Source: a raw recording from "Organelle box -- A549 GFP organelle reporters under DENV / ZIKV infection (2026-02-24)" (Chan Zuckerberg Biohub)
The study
Live human A549 lung adenocarcinoma cells, each well carrying one GFP-tagged organelle marker, are imaged every 6 h on a spinning-disk confocal in two uninfected wells, a dengue-virus well and a Zika-virus well. The collection allows organelles and cell shape to be compared across these conditions.

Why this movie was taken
It is one of 9 dengue fields with this marker, all from well C2, and was not chosen for what it shows. Left panel: GFP-TOMM70, marking the mitochondrial outer membrane, as a maximum projection that may not span the full cell depth (gamma 0.7, fixed contrast; brightest parts can saturate). Right panel: label-free phase of the same field, one plane. There are 4 frames, at 0, 6, 12 and 18 h after the first; filming began a few hours after virus was added, with no exact time or dose given. Scale 0.352 µm per pixel. No channel shows which cells are infected. Cells can move, divide or detach unseen between frames. Bleaching, drift and focus are uncorrected. Fields of one well may overlap and are not independent replicates.

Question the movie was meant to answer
In a dengue-exposed well, do the distribution, shape or brightness of TOMM70-labelled mitochondria, or the cells' number and appearance in phase, change over 18 h, and if so how?

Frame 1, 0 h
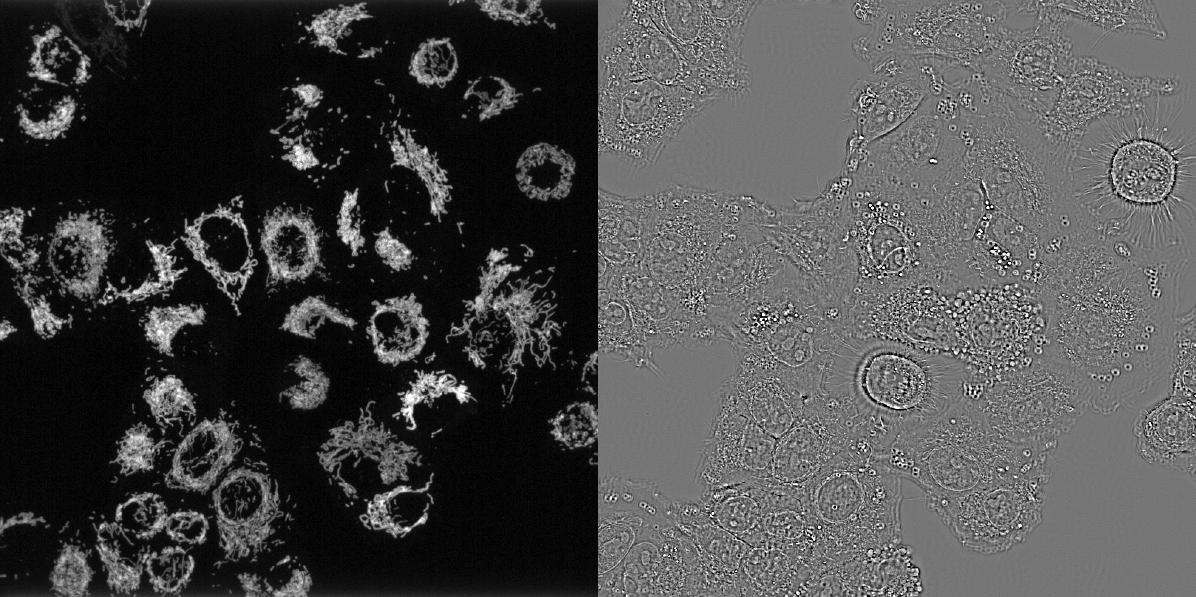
These A549 lung carcinoma cells keep most of their mitochondria close to the nucleus, a balance set by motor transport along microtubules and by fusion and fission. TOMM70 sits in the outer membrane, where it receives chaperone-bound precursor proteins for import; in other work it also links the antiviral adaptor MAVS to downstream signalling (PMC7583919). Dengue replicates on ER membranes, which contact mitochondria. Earlier studies report opposite outcomes: elongation through reduced DRP1 activity (reviewed in PMC12469820), and impaired fusion through mitofusin cleavage, the latter in A549 cells themselves (PMC4696832). The experiment asks whether such remodelling, or cell loss, appears over 18 h.

At this early stage the networks look largely intact but vary from cell to cell. Some cells wrap the nucleus in a ring, others gather mitochondria into a crescent on one side, and a few spread long, separate tubules outward; short fragments are sparse. The cells form flat, mostly joined islands. Two have rounded up while still anchored by radiating retraction fibres, so they are probably in mitosis. One spaces its mitochondria around a cleared centre; the other packs them to one side, so stress rounding is harder to exclude there. Two adjoining central cells are packed with refractile vesicles or droplets, yet one keeps a mitochondrial ring and the other a crescent. Uninfected fields of this experiment also contain rings, crescents, rounded and vesicle-packed cells, so nothing here identifies an infected cell.

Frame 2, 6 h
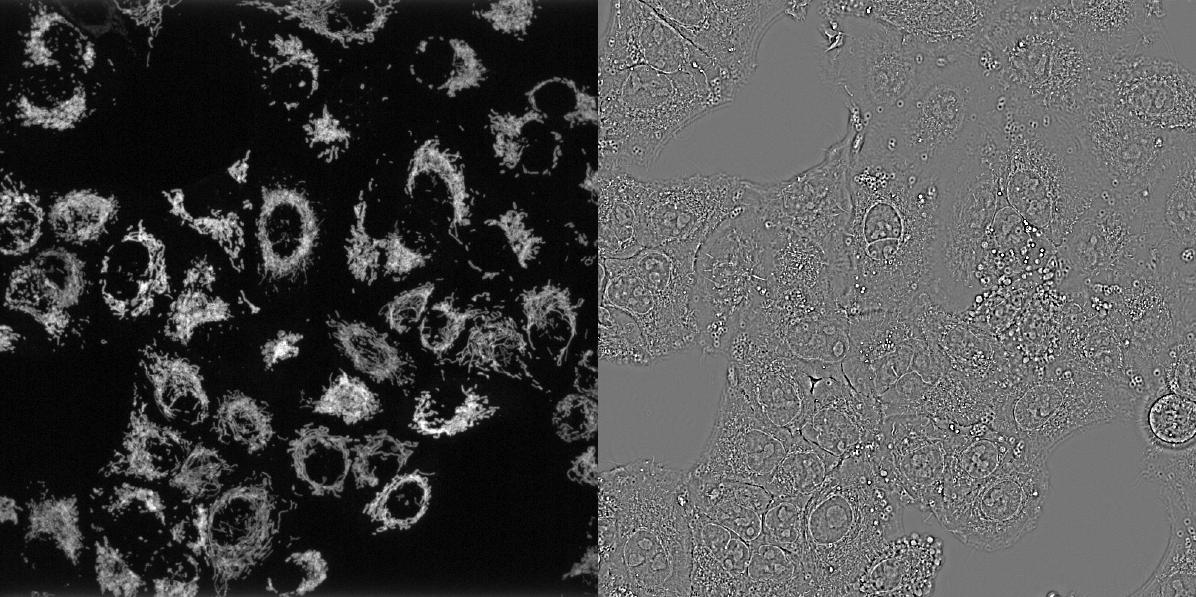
Over these 6 h the population keeps spreading and probably dividing, with no general mitochondrial collapse. Both rounded cells are gone, and flat cells occupy their places, with close pairs near both sites. This favours the earlier reading of mitosis, although the divisions themselves fell between frames and migration could also have brought cells in. A different cell is now round at the right edge. More TOMM70-positive cells occupy the field and cell-free gaps shrink from roughly 23% to 16% of it, so any cell loss has not outweighed growth, spreading and immigration.

Mitochondria are being repositioned rather than broken down. A bright crescent that capped one side of a nucleus now appears to cup the other, if this is the same cell; microtubule transport or nuclear rotation could do this. The central ring has lengthened with its cell. Of two neighbours to its left, one seems to have closed its crescent into a ring while the other opened its ring into a crescent, both still tubular. TOMM70 brightness within the networks slips by about 6%, inside the 1–11% range of three uninfected fields over the same interval. Both vesicle-packed cells appear to persist, with mitochondria still around their nuclei. A dengue effect is therefore not apparent, though infection may be sparse or still early.

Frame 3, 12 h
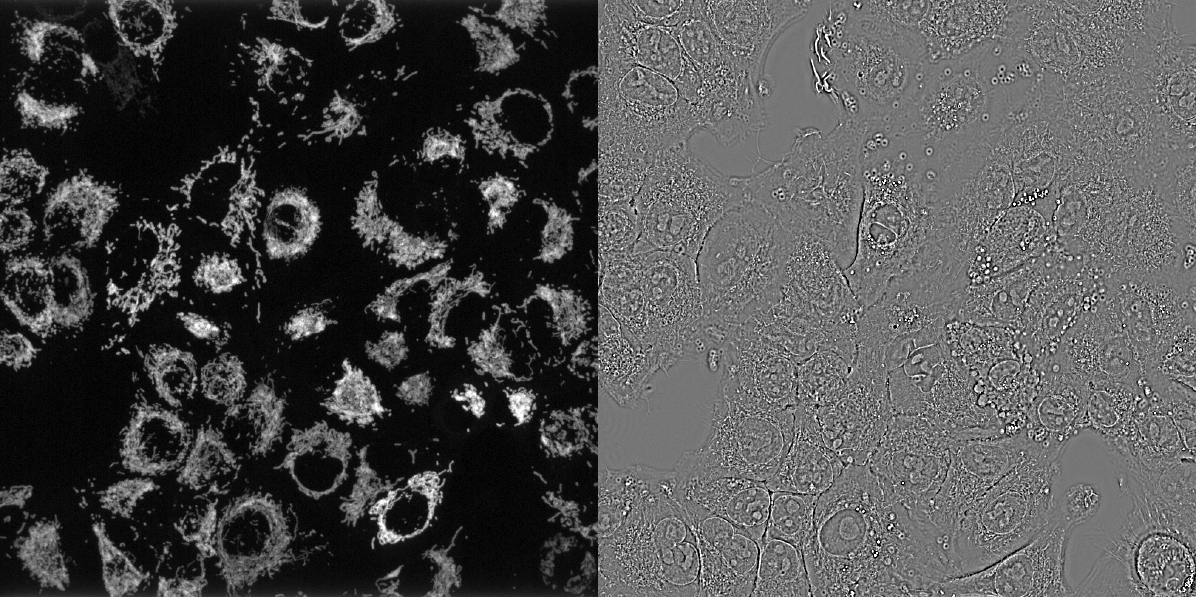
The population is still growing and rearranging, with no shared mitochondrial collapse. The round cell at the right edge is gone, and another has rounded farther down that side, probably entering mitosis. Where one cell held a bright crescent, two small neighbours, each with its own nucleus, now carry compact, equally bright mitochondrial clusters. Their summed TOMM70 signal is close to that of the earlier crescent, as expected if daughters shared out one parent's mitochondria, but no division was caught. Two dimmer, compact networks nearby lie in vesicle-packed cytoplasm; whether they descend from an elongated network seen earlier or from the vesicle-packed cells cannot be decided at this interval. Cell-free space falls to roughly 7% as cells spread. One small, round, blebbed body without detectable TOMM70 signal, in the lower-right gap, may be a dying or shed cell.

Mitochondrial layouts diverge. The central ring has shortened and thickened, reversing its earlier lengthening, while two networks to its left have loosened into branched tubules with some short pieces. A mitochondrial strand crosses the central ring along the partition of its sharply outlined nuclear region, which suggests cytoplasm between two nuclei. Refractile vesicles lie among several neighbouring cells, perhaps because the vesicle-rich cells moved apart. Without an infection marker, ordinary cycling and spreading explain these changes as well as dengue does.

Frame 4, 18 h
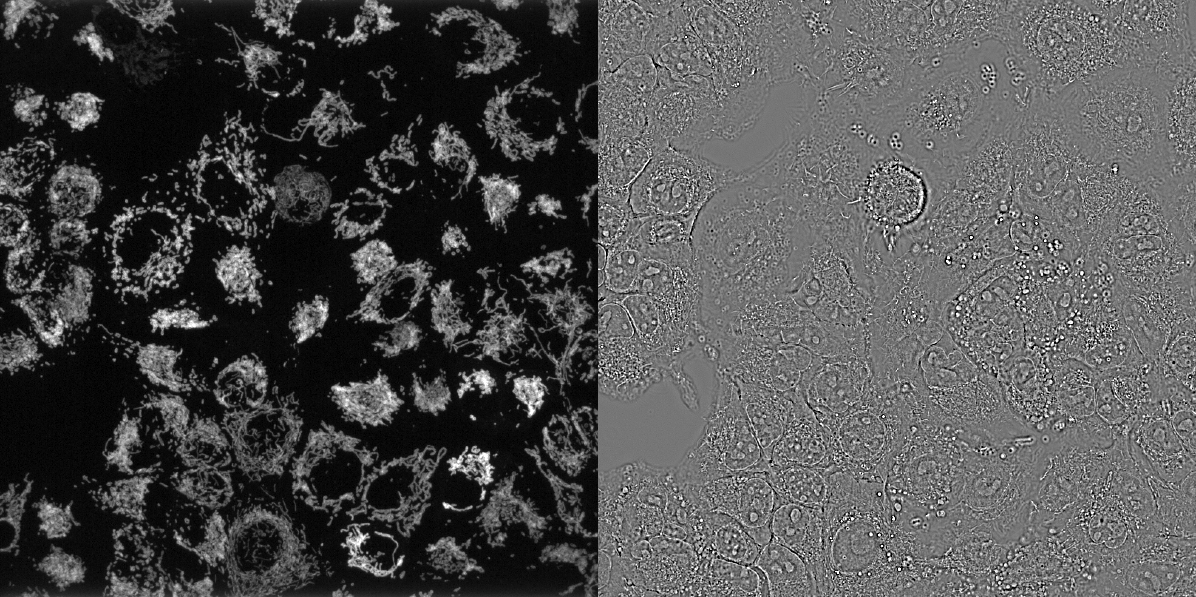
The population keeps growing and, by indirect evidence, dividing. One unusually bright perinuclear ring is gone, and two similarly bright, partial networks lie beside its former place, each holding about half of its summed TOMM70 signal; this makes them probable daughters. The cell that had rounded at the right edge is no longer round, again favouring mitosis over death. The central ring cell, or one very near its place, has now rounded on retraction fibres. Its mitochondria are dim, fine and spread throughout the cell, as mitotic fission and dispersal would produce (PMC8595210). Rounded cells in uninfected fields look alike, so mitosis is favoured, although stress is possible and part of a tall cell may escape the projection.

Two loose networks left of centre have broken into many short pieces, suggesting more fission or less fusion: their longest connected stretches are now only about 40–46 µm, against 70–116 µm at 12 h. Other cells keep long tubules. Spreading cells have closed the lower-right gap, leaving roughly 3% of the field open. Vesicles remain abundant right of centre. TOMM70 brightness within the networks drops a further 8% or so, while three uninfected fields stay level over this interval; dilution, bleaching or focus could cause this as well as infection. By 18 h, no population-wide mitochondrial collapse or obvious cell loss has appeared. Short pieces make up about a fifth of total mitochondrial length here, the upper end of the uninfected fields, and fewer in two other dengue fields, so the local fragmentation cannot be assigned to dengue.

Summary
A549 cells hold mitochondria near the nucleus through microtubule transport and shape them by fusion and fission. Dengue replicates on ER membranes that contact mitochondria, so infection could alter this arrangement. At 0 h, TOMM70 outlined rings, crescents and long tubules in flat islands with open gaps, and two cells were rounded on retraction fibres. By 6 h both were flat or replaced, which suggests mitosis, and more cells occupied the field. At 12 h, two small bright cells lay where one bright crescent had been, probably as daughters, while two networks left of centre loosened. By 18 h those networks had broken into many short pieces, a second bright cell had apparently given way to two, and spreading cells had closed the lower-right gap. A newly rounded cell near the centre held dim, fine, dispersed mitochondria, like rounded cells in uninfected fields. Throughout, the population grew and tightened while individual cells repositioned their mitochondria; the divisions themselves fell between frames.

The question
The movie answers this partly. Mitochondrial distribution and shape change in individual cells: crescents shift between 0 and 6 h, and two networks loosen by 12 h and fragment by 18 h. Other cells keep tubules, and no shared perinuclear collapse or elongation appears. Short pieces rise from about 15% to 20% of mitochondrial length across the field, but uninfected fields reach 17–20% and two other dengue fields stay near 16%. TOMM70 brightness within the networks falls by about 12–16% over 18 h, and by 10–16% in the two other dengue fields, against 2–10% in three uninfected fields. This modest difference comes from one dengue well that began slightly brighter, and bleaching and focus are uncorrected, so it is a lead rather than an effect. Comparing 0 with 18 h, TOMM70 and phase together show roughly 40 cells becoming 65 or more, cell-free space shrinking from about 23% to 3%, and persistent vesicle-rich cells, without evident widespread death. Uninfected fields also fill in and contain vesicle-packed cells. Whether dengue causes any of this is not answered: infected cells are unmarked, and infection may be sparse or early.

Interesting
1. The two fragmenting cells left of centre appear unusually broad and flat beside compact neighbours. They could be infected, stressed, polyploid or senescent. Dengue protease cleaves mitofusins in A549 cells (PMC4696832), which would favour short pieces, but the cause here is unknown and tracking is only moderately certain. Staining for dengue NS3 or dsRNA, DNA content and phospho-DRP1 would separate these options.

2. The central ring cell has a sharply outlined nuclear region that is already partitioned in two at 0 h and stays so at 6 and 12 h, with nucleolus-like bodies on both sides; a mitochondrial strand follows the partition at 12 h. A binucleate cell is the simplest reading, with a lobed nucleus or one cell inside another as alternatives. The cell rounded at nearly the same place at 18 h is probably this one, entering mitosis or rounding under stress. Confidence is moderate for two compartments and low for the cause; membrane and DNA dyes, z-stacks and 10-min imaging would test it.

3. Bright TOMM70 cells seem to yield similarly bright pairs by 12 and 18 h, and in both cases the pair's summed signal is close to the parent's, suggesting that daughters share out one inherited pool. Confidence is moderate. Lineage tracking with a mitochondrial mass dye would show whether brightness reflects reporter level or mitochondrial content.

